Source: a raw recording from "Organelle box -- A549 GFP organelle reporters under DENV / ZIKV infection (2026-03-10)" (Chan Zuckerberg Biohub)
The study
Live A549 human lung adenocarcinoma cells, each well carrying one GFP-tagged organelle marker, were imaged in 3D every 6 h on a spinning-disk confocal in two uninfected wells, one Dengue-virus well and one Zika-virus well. With this marker there are 16 Zika, 16 Dengue and 31 uninfected fields. Fields of one well may overlap and are not independent replicates.

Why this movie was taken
It is one field of the Zika well, not chosen for what it shows, so it may be uneventful. Left: GFP-tagged SLC3A2, a plasma membrane marker, as the archive's maximum projection, which may not span the cells' whole depth (gamma 0.7, fixed contrast; the brightest parts can saturate). Right: label-free phase, one plane, reconstructed from brightfield. Scale 0.353 µm per pixel. Four frames, at 0, 6, 12 and 18 h after the first; filming began a few hours after virus was added, exact delay and dose not given. No channel reports which cells are infected. Cells can move, divide or detach unseen between frames. No correction for bleaching, drift or focus was added.

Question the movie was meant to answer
In a well given Zika virus, do the SLC3A2-GFP signal, cell shape, cell number or phase texture change over 18 h, and if so in which cells and frames?

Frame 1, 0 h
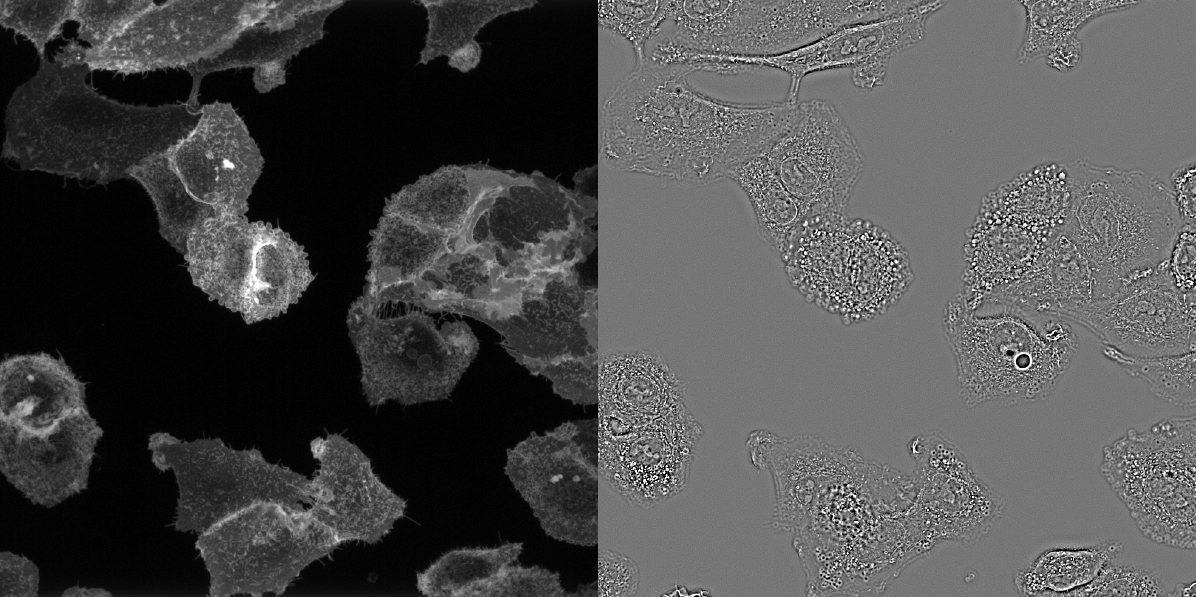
These A549 lung carcinoma cells carry GFP on SLC3A2 (CD98 heavy chain), a single-pass glycoprotein that brings amino-acid transporters such as LAT1 to the plasma membrane and also binds β1 integrins. The label therefore outlines surface folds, protrusions and contacts, plus any membrane taken inside. Zika virus, known from other work, enters by endocytosis and replicates on ER membranes; swelling, vacuolation and death usually come later. The experiment asks whether the surface, shape, number or texture of the cells changes over 18 h.

At this first time point the cells are attached in loose islands, and their states already differ. Several are flat and spread, with fine surface texture and smooth phase. Others, notably the central pair and the outer cells of the neighbouring cluster, are studded with round, SLC3A2-lined blebs that match coarse beads in phase. The pair's shared border is brightest, probably because apposed, folded membranes stack in projection. Thin fibres, either retraction fibres or filopodia, bridge the cluster to the cell beneath it, where SLC3A2 rings large vacuoles, one conspicuous in phase, perhaps macropinosomes.

Blebbing could reflect infection, stress or ordinary cortical contractility. With no infection reporter and no earlier frame, its cause cannot be assigned, and the signal differences between cells may simply be expression.

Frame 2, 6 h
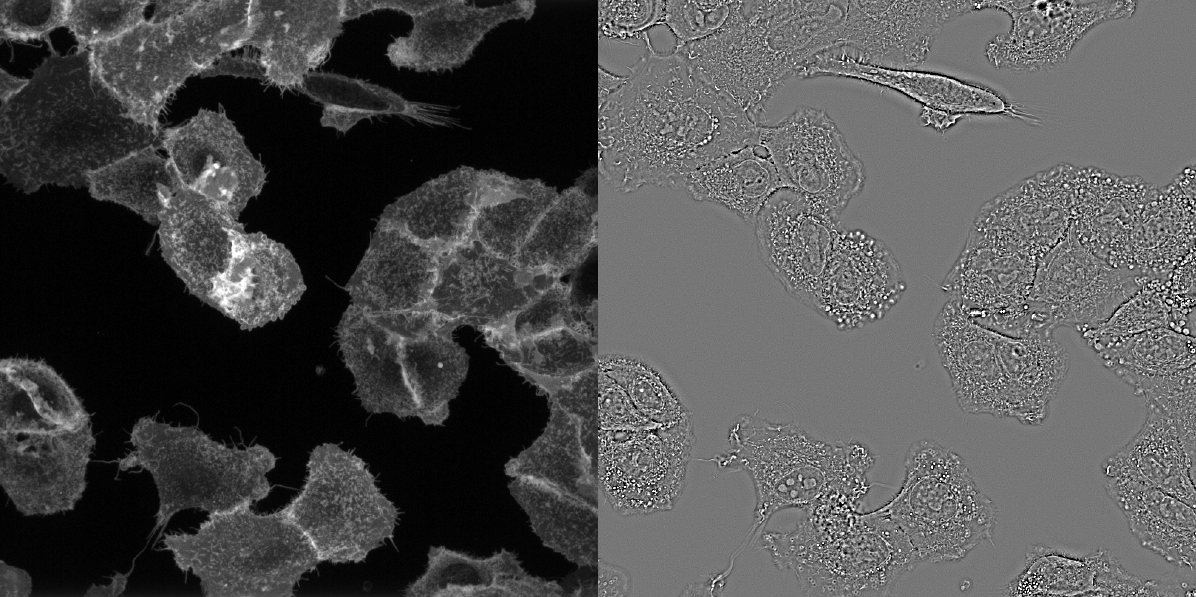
Blebbing has eased in some cells and begun in others. One of the central pair has replaced its round blebs with short ridges or microvilli and elongated, while its partner keeps a beaded outer rim. The outer cells of the neighbouring cluster are smoother too. Beside them, though, where a flat, smooth cell lay, two narrower cells with coarse phase beads now share a straight border; either that cell divided or beaded neighbours moved in. An actomyosin cortex re-attaching to the membrane would explain the smoothing, so blebbing was reversible in those cells rather than the start of death; recovery from handling or recent division is possible.

The cluster has tightened, closing its fibre-bridged gap. Where one vacuolated cell sat beneath it, two cells now share a straight SLC3A2-rich border, and the large vacuoles are gone. The upper cell at the left edge has likewise become two. Division probably explains both pairs, though neighbours could have moved in. Elsewhere a spindle-shaped cell lies further out from the upper sheet, fibres at its free end, and a cell in the lower trio has drawn in, leaving long tethers.

The SLC3A2-rich patches in the central chain are broader, through membrane overlap or internalisation. Nothing here is specifically viral.

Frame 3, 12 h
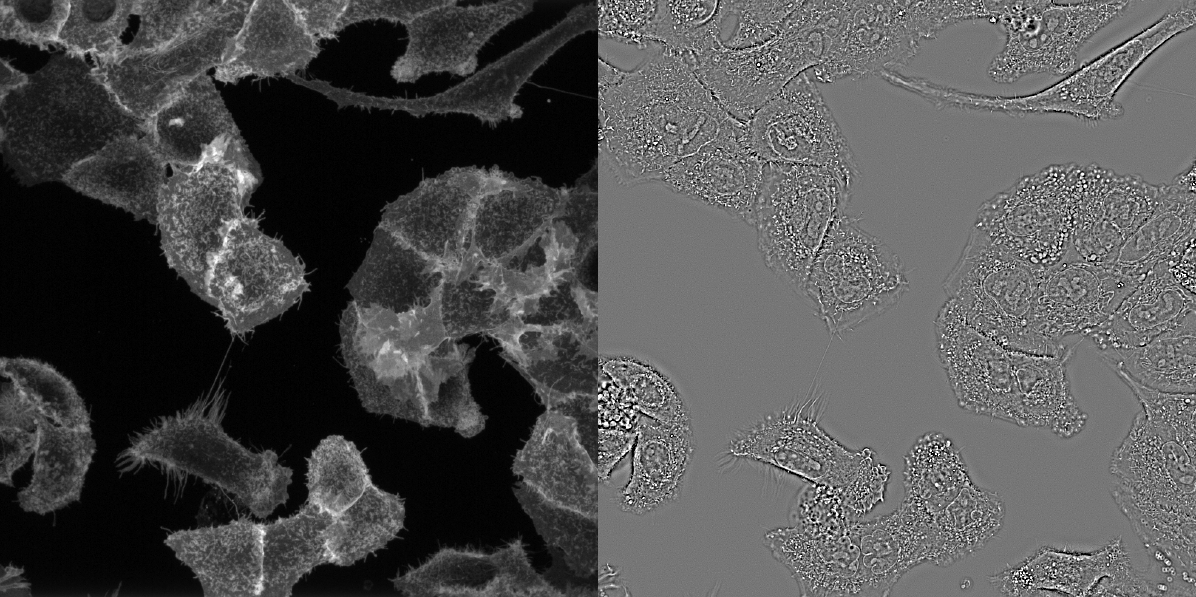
Most cells are spreading, crawling and probably dividing, but at least one now looks unwell. The blebbed partner of the central pair has recovered too: its beaded rim is now a thin lamella with short SLC3A2-rich ridges and filopodia, strengthening the view that its blebbing was reversible. In the right-hand cluster, the upper outer cell, blebbed at 0 h and eased at 6 h, has small rounded blebs and coarse phase beads again, so blebbing can recur in a cell. A cell at the left edge is different: much coarser, larger beads fill it, with a radiating SLC3A2 pattern above, perhaps early death in one of the two cells that appeared there at 6 h.

In the cluster, smooth, bright SLC3A2 sheets with ruffled edges now cover its lower pair, probably lamellipodia sliding over or under neighbours, since stacked membranes would brighten without new SLC3A2. The spindle cell has stretched away with a long trailing tail. The lower-left cell has gained a fringe of probable retraction fibres and, pulling back, exposes a coarse body with very little SLC3A2, present since 0 h: a dead remnant or a cell barely expressing the tag.

Two lower cells now appear as about four, divided by bright new borders, suggesting unseen divisions. Infection could still be present, but nothing identifies it.

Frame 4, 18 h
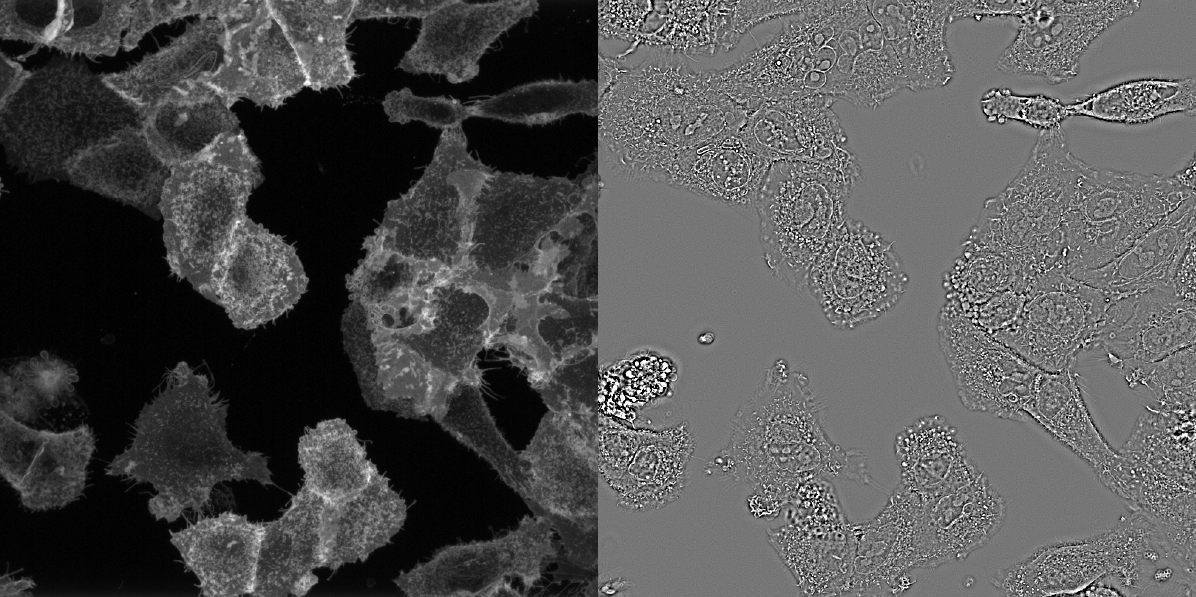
Blebbing keeps coming and going. The upper cell of the right-hand cluster, beaded at 12 h, is now flat with fine SLC3A2-rich ridges and extends to touch the spindle cell. Blebs have instead appeared just below it, where one flat cell with a single nucleus has given way to two beaded, nucleus-like profiles, probably a recent division, and, small, around the lower central cell's rim. This fits local, reversible loosening of membrane from cortex, though it could also mark stress.

The spindle cell has pulled in its tail, leaving a dotted membrane trail; two bodies now meet at a narrow neck, either daughters or a newcomer. The lower-left cell has lost its long fibres and spread. In the cluster, the smooth overlying sheets have rearranged around large SLC3A2-edged holes, either gaps between lamellae or macropinosomes, and a cell of its lower pair has stretched a long process to the neighbours below.

At the left edge, the damage has spread. Beside the coarse cell, a neighbour that was smooth with a clear nucleus at 12 h is gone from its place; a rounded body crowned with petal-like SLC3A2-lined blebs stands there, with membrane scraps on the ground it covered. Both are probably dying. Most cells remain attached, and these two cannot be tied to Zika without an infection marker.

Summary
SLC3A2 (CD98hc) escorts amino-acid transporters to the plasma membrane and binds integrins, so its GFP tag follows surface folds, contacts and internalised membrane. At 0 h several A549 cells were blebbed, notably the central pair and the outer cluster. By 6 h some had smoothed while cells beside them in the cluster became beaded; the pair's second cell recovered by 12 h, as expected if cortical actomyosin re-attached to the membrane. Blebs returned or appeared in cluster cells at 12 and 18 h. Cells also crawled: a spindle cell left the upper sheet by 6 h, stretched by 12 h and shortened by 18 h, while the lower-left cell lost its tethers and spread. New SLC3A2-rich borders at 6 and 12 h, and paired nuclear profiles at 18 h, suggest divisions, though none was caught. Smooth overlapping sheets in the right cluster, present at 0 h, shrank to small patches at 6 h and were extensive again at 12 and 18 h. At the left edge one cell coarsened at 12 h; by 18 h its neighbour had rounded into a blebbed body, and both are probably dying.

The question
Partly. Local changes are clear, but the movie does not show that Zika caused any of them. SLC3A2-GFP redistributed among contacts, ridges and sheets, while its average over cells stayed within about 6% of the first frame. The central pair's brightest patches, at 0 and 6 h, faded by 18 h, so general bleaching is an unlikely cause. Shape and phase texture changed reversibly in the central pair (0–12 h) and the upper cluster cell (12–18 h), and probably lastingly in two left-edge cells (12–18 h). Cells covered 49% of the field at first and 62% at the end; number probably rose, but movement across the edges prevents a firm count. There was no widespread rounding or detachment. In other work, A549 cells given Zika at about one infectious unit per cell began rounding near 24 h and had detached by about 60 h [PMC9431523], so modest change here does not exclude infection. Coarse phase beads were denser here (0.24–0.42 per 100 µm²) than in three uninfected fields examined (0.04–0.13), but already so at 0 h, so well differences or focus could explain it.

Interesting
First, blebbing reversed, recurred and appeared in new cells. It could reflect a passing loss of membrane–cortex attachment, perhaps after division. Reversal is fairly certain, the cause is not; coarse-beaded pairs also occur in uninfected fields. Minute-scale imaging with actin and ezrin markers, in infected and uninfected wells, would test it.

Second, the right cluster's smooth SLC3A2 sheets shrank and returned, with holes at 18 h. They are probably lamellae sliding over neighbours, but the projection cannot separate these from macropinocytic cups. I am moderately confident. The original z-stacks, a mixed culture of two membrane colours and a fluorescent dextran pulse would distinguish them.

Third, at 18 h an upper-sheet cell shows several smooth, rounded profiles in phase, most with a nucleolus-like body. They are probably lobes of a multiple or fragmented nucleus rather than the ER-derived vacuoles Zika can cause [PMC6971992], because an uninfected cell shows the same cluster in all four of its frames. A nuclear stain would settle it. The two probable deaths deserve viral NS3 or envelope staining, with blinded counts against uninfected fields.

